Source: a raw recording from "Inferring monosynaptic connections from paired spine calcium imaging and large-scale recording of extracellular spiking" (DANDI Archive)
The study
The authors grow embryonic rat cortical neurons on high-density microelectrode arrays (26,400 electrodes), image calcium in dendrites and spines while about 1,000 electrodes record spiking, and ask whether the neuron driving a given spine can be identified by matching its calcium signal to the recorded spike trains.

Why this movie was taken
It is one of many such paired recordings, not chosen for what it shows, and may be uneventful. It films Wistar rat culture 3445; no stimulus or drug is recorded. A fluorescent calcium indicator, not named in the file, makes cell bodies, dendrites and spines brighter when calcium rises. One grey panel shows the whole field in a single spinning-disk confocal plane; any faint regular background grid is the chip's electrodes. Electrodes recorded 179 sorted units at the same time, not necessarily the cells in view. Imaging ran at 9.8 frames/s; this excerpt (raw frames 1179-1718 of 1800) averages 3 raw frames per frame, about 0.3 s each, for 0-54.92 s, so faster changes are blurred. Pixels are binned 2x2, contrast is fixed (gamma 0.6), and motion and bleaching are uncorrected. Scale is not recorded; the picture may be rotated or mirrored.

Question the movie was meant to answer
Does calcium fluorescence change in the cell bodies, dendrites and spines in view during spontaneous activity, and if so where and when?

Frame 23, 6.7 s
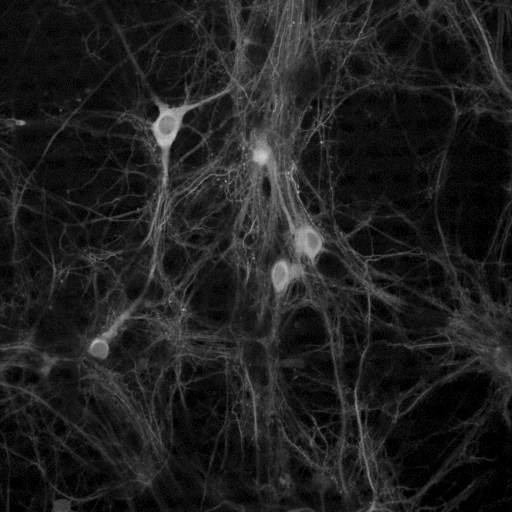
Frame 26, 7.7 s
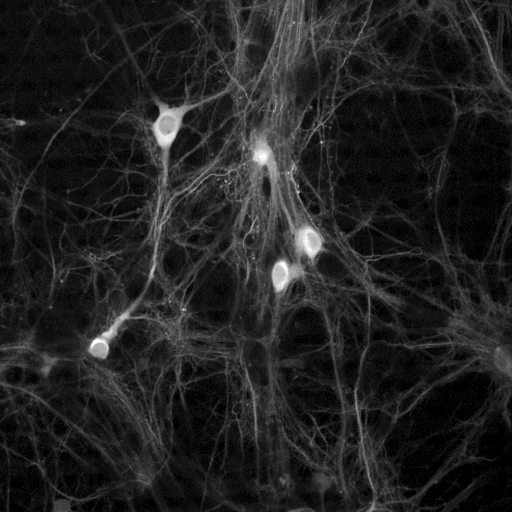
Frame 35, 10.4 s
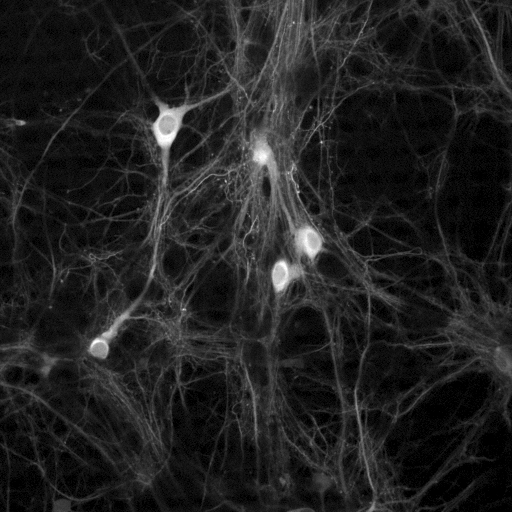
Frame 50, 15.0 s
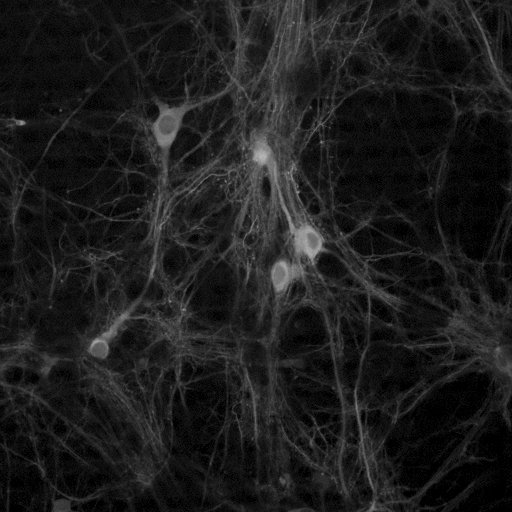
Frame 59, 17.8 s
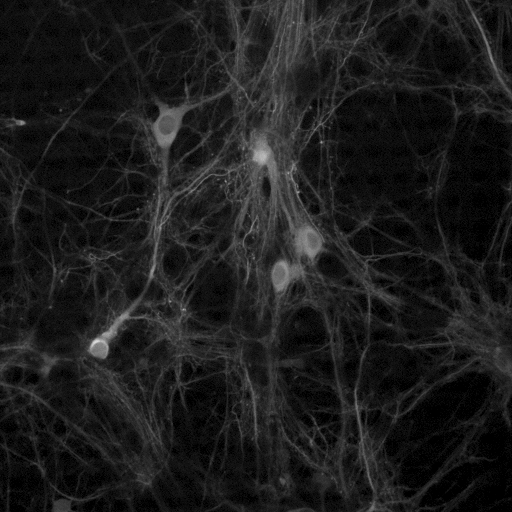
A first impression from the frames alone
A thin process lights across its branches every 1.5-2 s, largely independent of the network bursts. Seen: it stands out while the mesh is dim, for example at 6.1, 9.2, 14.1, 21.8 and 34.4 s. The notes count at least 27 lightings between bursts, with no solo soma in view to match. Summary: its lead over bursts is little more than chance predicts. Inference: it is probably the axon of a cell outside the field or focal plane with an intrinsic or locally driven rhythm. A near-regular cell inside a bursting network that neither ignites bursts nor is obviously stopped by them is unusual enough to follow. Because the process can be seen and lights apart from bursts, it is also an ideal case for matching calcium to an electrode unit.

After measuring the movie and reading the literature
A fibre that lights between bursts, not during
In a dish of rat cortical neurons, one widely branching fibre lit up 26 times in 55 seconds, was near its resting level just after 19 of 20 large network bursts, and usually lit again about three quarters of a second after a burst, so its rhythm is tied to the network rather than independent of it.

The fibre is real, but the central claim of independence is wrong.

When the mesh is dim, single-frame differences show one extensive arbor switching on: strands from the top edge, a pair beside the dark gap, and thin branches sweeping left, right and round in an arc. Factorisation finds the same arbor whatever number of components is used. Four of four separate pieces rise and fall together, correlations 0.97-0.99. One cell is most likely, with its body out of view; a tightly synchronous group is possible.

It lit 26 times in 55 s, median interval 1.84 s, CV 0.36, more regular than Poisson events through the same detector. Neither of the reader's refuters, Poisson intervals or separating branches, holds.

The reader thought the rhythm ran largely apart from the network. Yet just after 19 of 20 large bursts all four segments sit near baseline, and a lighting begins around only 1 of 20, where 6.7 are expected. The exclusion holds in both halves and across thresholds. It is weaker for small network events, 6-7 of 10.

Bright burst light could hide the fibre. But solo-sized lightings added to the burst frames were detected 20 of 20 times, without saturation. Weak participation in a few bursts remains possible. Averaging to 0.3 s could hide a very brief transient, though not make these gaps.

In the 16 intervals holding one large burst, the next lighting follows at a median 0.75 s, spread 0.24 s. This suggests the burst resets the rhythm. It is not proven: a clock with lightings deleted near bursts reproduces the flat dependence on elapsed time, and one with lightings delayed nearly reproduces the spread. Neither reproduces both. With only the largest bursts counted the tightness disappears, and counting all 30 events makes the slope negative. Nor is it shown that bursts cut short an ongoing lighting.

The likeliest account is a slow oscillating neuron held down by large bursts and then released. Inhibition or after-hyperpolarisation is inference and untested. None of five other movies shows such a fibre: this is one arbor in one excerpt, with windows chosen after inspection.

The record does not mention it and no source paper was found. The nearest work opened, post-down-state neurogliaform cells in vivo, differs in timing; a 2021 paper on down-state-active interneurons, cited there, may be closer but was not available. The decisive step is to match this trace to the 179 sorted units.

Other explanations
1. Demixing artefact. Against: regression without NMF gives near-baseline after 19 of 20 large bursts in all four segments; injected lightings found 20 of 20. 5%.
2. Fully independent pacemaker (the reader's view). For: regular; lightings in 6-7 s with few big bursts; phase test over all 30 peaks null (p 0.23). Against: onset exclusion 1 of 20 against 6.7; longer intervals when a burst intervenes (p 0.006). 7%.
3. Suppressed by bursts but no reset: the clock runs on (deleted lightings), or lightings wait until the burst ends. Each explains one of the two latency measures, not both. 25%.
4. Several fibres of a small antiphase assembly. For: several parallel strands at the top. Against: r 0.97-0.99 at 0.3 s, which cannot exclude synchrony within a frame. 20%.
5. It triggers bursts, or belongs to the small MEA events. Small-event averages are weak and mixed (profile range p 0.17 in a check, 0.023; 10 events). 10%.
6. Depolarisation block in bursts: should leave calcium raised, but it is at baseline. 5%.
7. Drift, focus or bleaching: single-frame rises along one arbor while neighbours stay flat. Under 1%.
8. Averaging and excerpting: averaging 3 frames (0.3 s) blurs timing by up to a frame and could merge brief lightings or hide a very brief burst-time transient, but cannot create a 0.8 s gap at 19 of 20 bursts. One confocal plane hides the soma, not the timing. A 55 s excerpt could be unrepresentative; both halves agree.

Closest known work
Nearest opened: PMC10581691 (passages), Id2 neurogliaform interneurons in mouse cortex in vivo, which rebound strongly just after down states. Same: unusual timing relative to population states. Differs: in vivo, and they fall silent WITH the down state, so not antiphase. It cites Valero 2021, 'Sleep down state-active ID2/Nkx2.1 interneurons in the neocortex', by title nearer still, not opened.
PMC5444901 (passages opened): PV and SST cells regulate up/down transitions in vivo; no antiphase arbor in the passages read.
PMC5808224 (passages opened): model in which intrinsically oscillating adaptive neurons synchronise into bursts; same: intrinsic rhythm in bursting cultures; differs: such cells join the bursts.
PMC4673430 (passages opened): burst predictors fire in the 50 ms before network bursts; different timing.
PMC3644495 (passages opened): cortical MEA cultures show sparse tonic firing between bursts; same: between-burst activity; differs: no cell silent in bursts described in those passages.
Left as new: one arbor in a dissociated culture seen silent in large bursts and restarting at a fairly fixed delay. Ten searches did not find this, which is not proof of absence.

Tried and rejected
Against or null, all reported: neighbour subtraction gave burst residuals of opposite sign in different branches, so it was dropped. Phase vector strength with all 30 MEA peaks was not significant (R 0.22, p 0.23); pooled pre-versus-post level not different (p 0.19); small-event profile p 0.17. With 8 components NMF assigned burst-time peaks to the arbor (34 peaks) that the spatial regression does not confirm at full size. Offsets do not cluster at bursts (p 0.59); 9 of 9 lightings on before a burst were off after, but short lightings would often end anyway. Latency tightness lost at cut >=170 spikes (p 0.6); slope negative when all 30 peaks are used; silence after small peaks only 6-7 of 10; a masked clock reproduces the flat slope and a delayed clock nearly reproduces the latency spread. Burst windows and the >=120 cut were chosen after seeing averages, so p values are exploratory; the template was built from between-burst frames, which is why the injection check was needed.

